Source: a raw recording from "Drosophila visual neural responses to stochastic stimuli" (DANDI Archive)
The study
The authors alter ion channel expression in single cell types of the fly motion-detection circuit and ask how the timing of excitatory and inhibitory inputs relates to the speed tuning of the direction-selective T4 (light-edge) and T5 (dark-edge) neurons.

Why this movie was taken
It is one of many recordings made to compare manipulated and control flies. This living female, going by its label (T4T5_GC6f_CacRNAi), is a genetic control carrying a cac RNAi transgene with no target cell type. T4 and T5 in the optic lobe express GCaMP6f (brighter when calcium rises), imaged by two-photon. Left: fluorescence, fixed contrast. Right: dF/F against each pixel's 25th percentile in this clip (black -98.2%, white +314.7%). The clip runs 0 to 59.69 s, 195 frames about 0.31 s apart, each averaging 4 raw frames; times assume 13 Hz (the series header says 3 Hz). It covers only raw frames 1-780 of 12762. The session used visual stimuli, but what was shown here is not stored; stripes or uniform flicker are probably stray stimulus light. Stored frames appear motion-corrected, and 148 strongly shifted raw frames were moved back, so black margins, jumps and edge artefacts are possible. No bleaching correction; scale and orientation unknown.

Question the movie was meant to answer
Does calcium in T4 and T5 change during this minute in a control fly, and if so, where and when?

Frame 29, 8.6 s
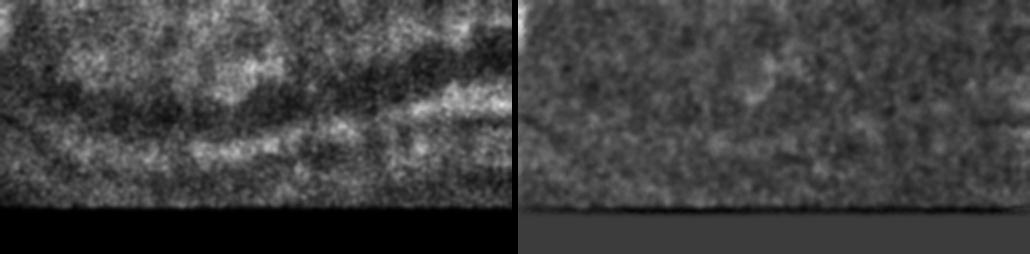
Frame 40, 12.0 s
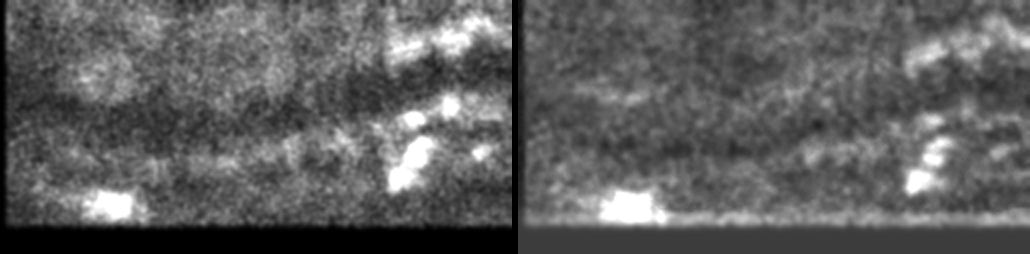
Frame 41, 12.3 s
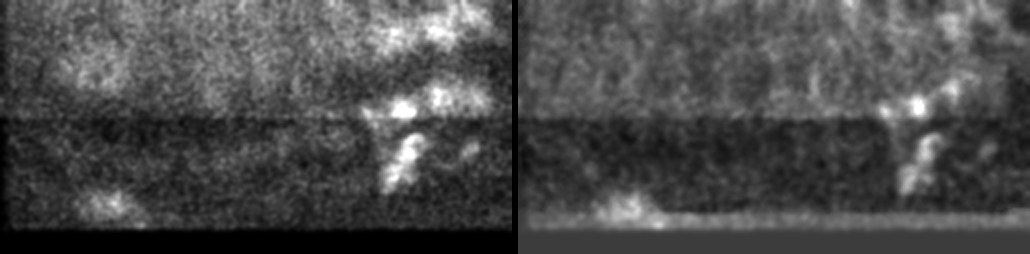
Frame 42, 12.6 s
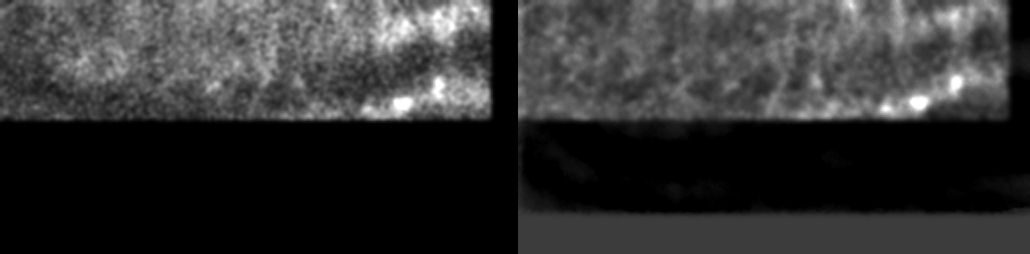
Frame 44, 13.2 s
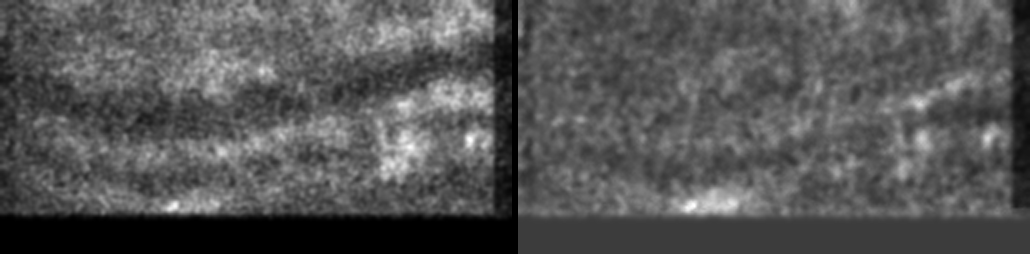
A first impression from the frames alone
Calcium patch travels along a single layer by about a third of the imaged width in about 2 s. Seen: a bright patch enters at the lateral edge at 11.1 s, is an elongated arc along the margin at 11.7 s, compact and intense at 12.0 s, and lies about a third of the width from its start at 13.2-13.5 s, where it fades. The tissue moves much less. No equally strong partner is seen across the gap in the broad territory. Established: an edge crossing the eye should activate retinotopic neighbours in turn. Inference: the neurites may belong to one direction-specific layer, which would explain why only one layer shows the sweep. A wave spreading through the circuit itself is an alternative. Missing data at 12.3-12.9 s hide the middle step.

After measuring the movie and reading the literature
Moving calcium patch repeats on cue across flies
A glowing patch slides along one strip of motion-detecting nerve cell processes in about two seconds, and because four of five other flies show ordered slides in the same few seconds and the direction later turns round, the likeliest cause is an edge moving across the fly's view.

The decisive test, whether the patch's speed follows the edge's speed, cannot be run: the stimulus and scale are not stored. In this movie the margin sweep happens once, and no reverse sweep appears at the second rise, when part of the margin is blank.

T4 and T5 cells form a map of the visual field, and their terminals sort into four lobula plate layers by preferred direction (established). A moving edge should light neighbouring terminals in order, mainly in one layer.

The patch is real. It enters at the left edge at 11.1 s and moves inward at about 86 px/s to x ~ 200 of 514 by 13.2 s, where it fades. It is the only such run on that margin in the clip. Tissue shifts at the measured positions were 2-8 px. The movement is already clear in frames 37-40, before rows go missing, so splicing did not make it; averaging four raw frames can lengthen the patch but not move it between frames. From x ~ 100 the strip lies on the image's lower border, so where it ends is unknown. A partner across the gap matches in late frames (p = 0.006, frames picked afterwards) and is absent in early ones.

The cause comes mainly from the other flies. Dark-pixel background follows one timetable in six of six movies, as stray light from a shared stimulus would. The patch moves during the first slow rise. In the other five flies, ordered sweeps (R2 at least 0.8) occur in 4 of 5 at the first rise and 5 of 5 at the second, 13 of 20 rise/fall windows in all, against 1 of 25 windows between events. Direction turns by 170-190 degrees between rises in 3 of 5 with good fits to both; the other two turn but less cleanly. The strongest strip changes in 5 of 5. A fixed latency gradient would not turn round, and a spontaneous wave would not share a clock.

Against: first falls are ordered in 1 of 5, two plateau windows hold sizeable activity, and this movie's motion-contaminated activity trace does not correlate with the others.

What is seen is the displacement, the shared timetable and the turning of direction in other flies. That an edge caused it, and that the strip is a lobula plate layer, is inferred. The source paper could not be opened. The nearest opened paper, PMC8769539, already describes retinotopic T4/T5 terminals answering full-screen edges. The finding is ordinary, useful mainly for recovering stimulus timing.

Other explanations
1. Tissue movement carrying one bright structure: <2%. ~180 px of travel against shifts of 2-8 px at the measured positions.
2. Splicing, motion correction or frame averaging: <2%. Frames 37-40 show no missing rows across the patch and already show displacement. Averaging 4 raw frames (0.31 s) can smear a patch into an arc by about 26 px at this speed, but cannot carry it across frames. Per-pixel dF/F is not the source: the patch is measured in the fluorescence panel.
3. Stray screen light: <2%. Local patch, remains after common-mode removal.
4. A wave in the circuit without a moving stimulus: about 4%. Shared timing in six movies and turning of direction in the others argue against; not excluded in the main fly by its own data.
5. Full-field brightening with a fixed latency gradient: about 5%. A fixed gradient would not turn round between rises (3 of 5 clean cases).
6. The strip is T5 lobula or T4 dendrites rather than lobula plate terminals: about 25%. Unlabelled anatomy; changes the compartment, not the sweep.

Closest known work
PMC8769539 (opened in passages) is nearest: GCaMP6f in T4/T5 terminals in the lobula plate, ON and OFF edges at 20 deg/s across the full screen, retinotopic organization, opponent adjacent layers. Same: cells, sensor, principle. Differs: cells treated as separate regions; no frame-by-frame sweep in the passages read. Left as new: only the visual display of the sweep, nothing in principle.
PMC7069908 (review, opened in passages): T4 answer ON edges, T5 OFF edges; each lobula plate layer codes one direction.
PMC5047565 (opened in passages): topographic calcium maps of T4/T5 terminals to gratings, time-collapsed, GCaMP5.
PMC5582866 (not opened; abstract): four directional subtypes of T4 and T5.

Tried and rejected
Automatic component search missed the margin patch in the main movie and chose a cluster at x ~ 408; the margin kymograph finds it. The first kymograph script stopped at blank frame 42. Local-activity correlation of the main movie with the others is -0.07 to 0.22; motion jumps contaminate that trace. Its dark-pixel trace also has motion spikes at 3.4, 28.3 and 54.5 s. Partner across the gap: absent early, significant late, on post hoc frames. Template-matched shifts are approximate (2-px sideways step, correlation 0.82-0.90 in frames 37-45). The sweep speed against edge speed test could not be run.

